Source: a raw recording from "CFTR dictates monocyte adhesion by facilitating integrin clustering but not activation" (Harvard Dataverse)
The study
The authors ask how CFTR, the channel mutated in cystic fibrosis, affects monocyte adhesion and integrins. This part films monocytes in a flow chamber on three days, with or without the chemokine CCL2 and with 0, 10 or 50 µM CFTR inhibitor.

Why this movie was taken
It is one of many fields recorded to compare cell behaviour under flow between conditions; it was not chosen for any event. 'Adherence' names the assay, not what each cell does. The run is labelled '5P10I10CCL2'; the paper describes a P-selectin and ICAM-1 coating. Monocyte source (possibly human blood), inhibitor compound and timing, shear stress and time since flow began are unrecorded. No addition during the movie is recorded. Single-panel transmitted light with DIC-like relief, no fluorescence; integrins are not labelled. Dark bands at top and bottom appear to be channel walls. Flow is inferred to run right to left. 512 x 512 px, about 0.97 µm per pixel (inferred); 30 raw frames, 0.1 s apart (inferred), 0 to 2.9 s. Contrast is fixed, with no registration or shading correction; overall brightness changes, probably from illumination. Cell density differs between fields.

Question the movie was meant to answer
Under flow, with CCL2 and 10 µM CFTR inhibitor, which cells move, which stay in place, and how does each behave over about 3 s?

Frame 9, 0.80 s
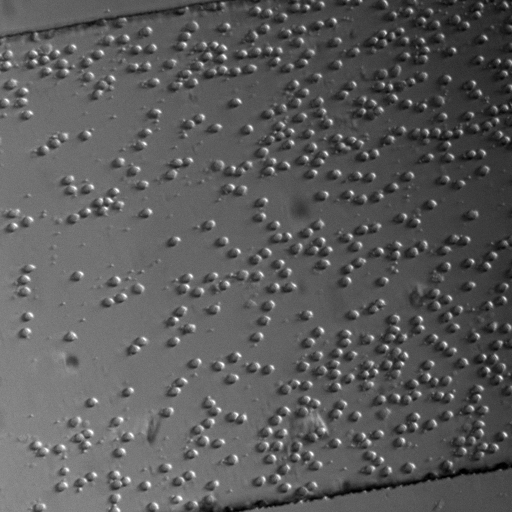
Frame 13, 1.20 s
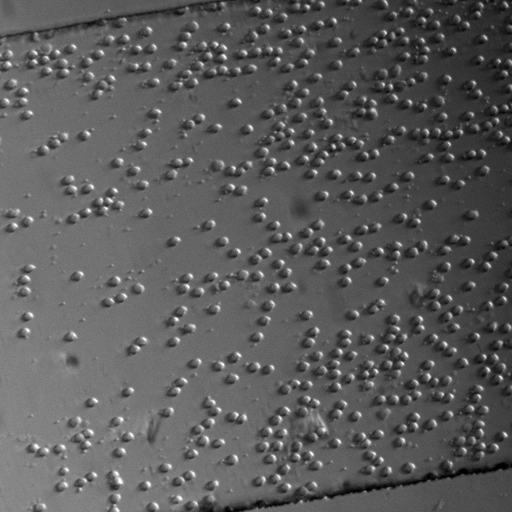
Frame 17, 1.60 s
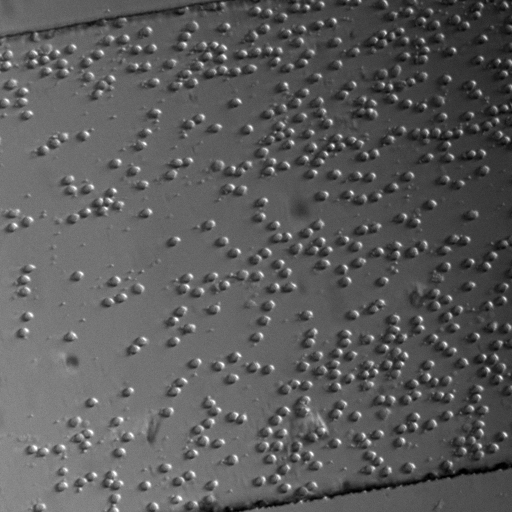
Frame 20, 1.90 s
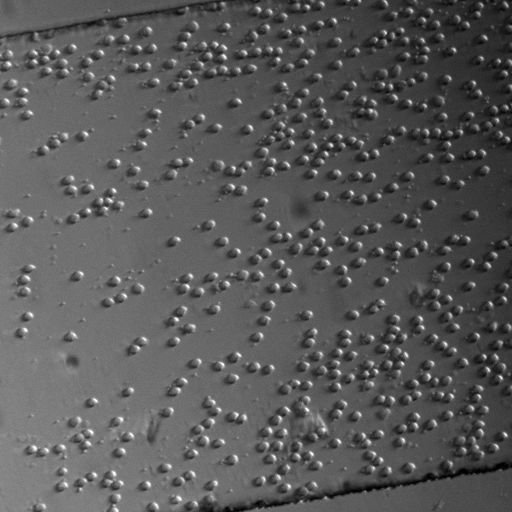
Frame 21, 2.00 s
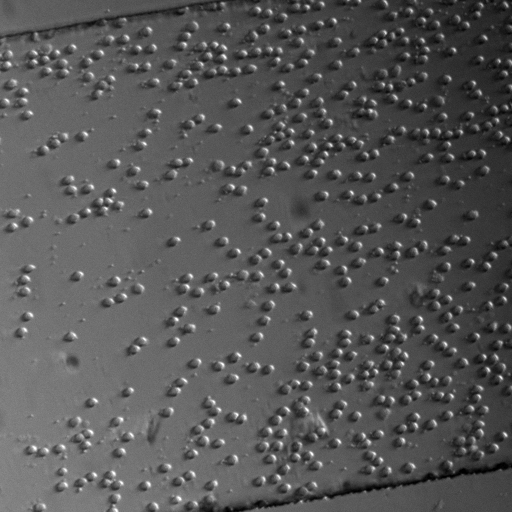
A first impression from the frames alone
Contact with a partner pauses a monocyte for about a second, but it then releases all at once and brakes on open coating. The cell briefly blurs as it steps at about 0.7 s, nears its partner by 1.3 s and is almost still until 2.30 s. By 2.40 s its place is empty, with a faint streak downstream, and a blurred cell then slows and sharpens tens of µm away. The partner does not shift. The pause therefore looks like contact or few-bond holding, not integrin arrest; a pause of about 1 s could be miscounted as adherence in a short assay. Abrupt loss without a clear preceding drift fits shared failure of a few loaded bonds. That the recaptured cell is the same one is probable, not certain.

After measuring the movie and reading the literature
Rolling monocyte hesitates beside neighbour, then jumps downstream
One slowly creeping white blood cell came to lie against another cell, stayed nearly still for about a second, then jumped about 40 micrometres downstream and braked until it rested against a different cell, but it had crept about as slowly before touching anyone, so contact is not shown to be what held it.

Not testable here: bond type, tethers, and the effect of blocking contact or integrins. A release difference between touching and free cells was tested and not found, with few events.

One monocyte at the downstream edge of the dense lower group does what the first reader described. At the start it is not free-flowing: for at least 0.6 s it creeps at 2.4 um/s with a clear gap to its neighbour. It steps downstream, lies beside that neighbour by about 1.3-1.4 s, and creeps at 1.8 um/s for about 0.9 s, slowest at 0.8 um/s. In the last 0.3 s the creep rises to 4.2 um/s, so release is not wholly without warning. In the 2.4 s frame the old site keeps a ghost of 22% strength while a smear lies 16-28 px downstream in the same exposure: this is best read as one cell leaving partway through the exposure. It travels 43 um, slowing through 241, 90, 53, 36, 9 and 4 um/s. Braking starts on open coating, but it finally rests against another adherent cell. The partner left behind moves no more than control cells. These are raw frames; drift is at most 0.14 px.

The cause offered, that contact paused the cell, is not established. The same cell was held similarly before contact. Across six movies, held mobile cells stepped away in 7 of 1,101 contact frames and 10 of 2,577 free frames (p = 0.30). For larger jumps by any held cell in the three CCL2 plus inhibitor movies it was 7 of 18,123 and 4 of 17,650 (p = 0.55). I then looked at all 13 large-jump candidates: 9 are distinct and clear, in 4 of 6 movies, and 6 of the 9 began from touching cells. That leans towards a contact association, as do two field-3 episodes in which touching pairs jump together. But in the dense fields about 72% of held cell-frames have a neighbour within the wider limit, so 6 of 8 there is unremarkable. The automated contact labels were also imperfect. A modest contact effect remains possible.

The better account, inferred rather than seen, is stop-and-go rolling: a few substrate bonds or tethers hold, fail close together, and reform downstream. A brief integrin bond cannot be told from a selectin one. Tether breakage followed by a microjump, or a very large jump when several fail within half a second, is published for neutrophils on P-selectin and reviewed; transient aggregation with adherent cells is also known. The source paper could not be opened; the record does not mention such pauses. The caution that a cell nearly still for a second need not be adherent is fair, but ordinary.

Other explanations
1. Contact itself holds the cell (weak cell-cell bond, steric lodging or flow shielding): about 20%. For: slowest creep (0.8 um/s) falls during contact; it re-stops against a second cell; most by-eye jumps start from touching cells; in field 3 touching cells jump together as pairs in 2 events, so cells can stick to each other. Against: the pre-contact hold of at least 0.6 s at 2.4 um/s; the partner lies beside the path, not across it; free cells hold and jump too (3 of 9 clear events). Untested: blocking cell-cell bonds.
2. Brief integrin (LFA-1/ICAM-1) bonds as the main hold: cannot be separated from selectin holding; a version of the best explanation, about 10-20% within it. The reader's 'not integrin arrest' is fair for stable arrest but not for brief integrin bonds.
3. A different cell arrives downstream: under 3%, given ghost and smear in one exposure and the vacated site.
4. Imaging artefact (drift, repeated or blended frames): under 2%.

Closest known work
Nearest: PMC4928115 (passages opened): mouse neutrophils on P-selectin at 10 dyn/cm2; a breaking tether gives a forward microjump, and several breaks within about 0.5 s a very large jump. Same: abrupt jump, then slowing, on P-selectin. Differs: neutrophils, tethers labelled and seen, high known shear, no neighbour contact.
PMC8230032 (passages opened): review; tether breakage gives a transient speed increase, jump about 2 um. Our 43 um jump is about 20 times longer, closer to release and recapture.
PMC3281875 (passages opened): tumour cells collide with, transiently aggregate with and detach from adherent neutrophils; local shear measured. Differs: unlike cells.
PMC3656870 (passages opened): THP-1 monocyte tethers by AFM on VCAM-1 with MCP-1. Differs: no flow, other integrin.
PMC13685610 (passages opened): refers to the CF monocyte clustering study as the authors' own; no such pauses in passages read.
Left as new: only that one monocyte beside a neighbour did this; a contact effect on holding is not demonstrated.

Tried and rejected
Partner displaced by load: the 0.3 px y shift with the full template vanished with the lower half, so template contamination.
Different-cell rival: rejected by the frame-25 ghost and smear.
Contact-dependent release: two risk sets and two contact limits, no significant difference.
'No preceding drift': rejected, creep rises to 4.2 um/s.
Nudge of the downstream cell on arrival: 0.3-0.4 px shift, but match falls to about 0.85; not claimed.
Audit of the 13 automated jumps of at least 4 px: 1 false (NA field 1), 1 ambiguous (field 3, frame 6), 2 duplicates (second cells of the field-3 pairs), leaving 9 clear events: 6 touching, 3 not. A further free 'release' in the 2 px list (field 3, 39,254) was only a small step during steady creep, so the 2 px list includes weak events.

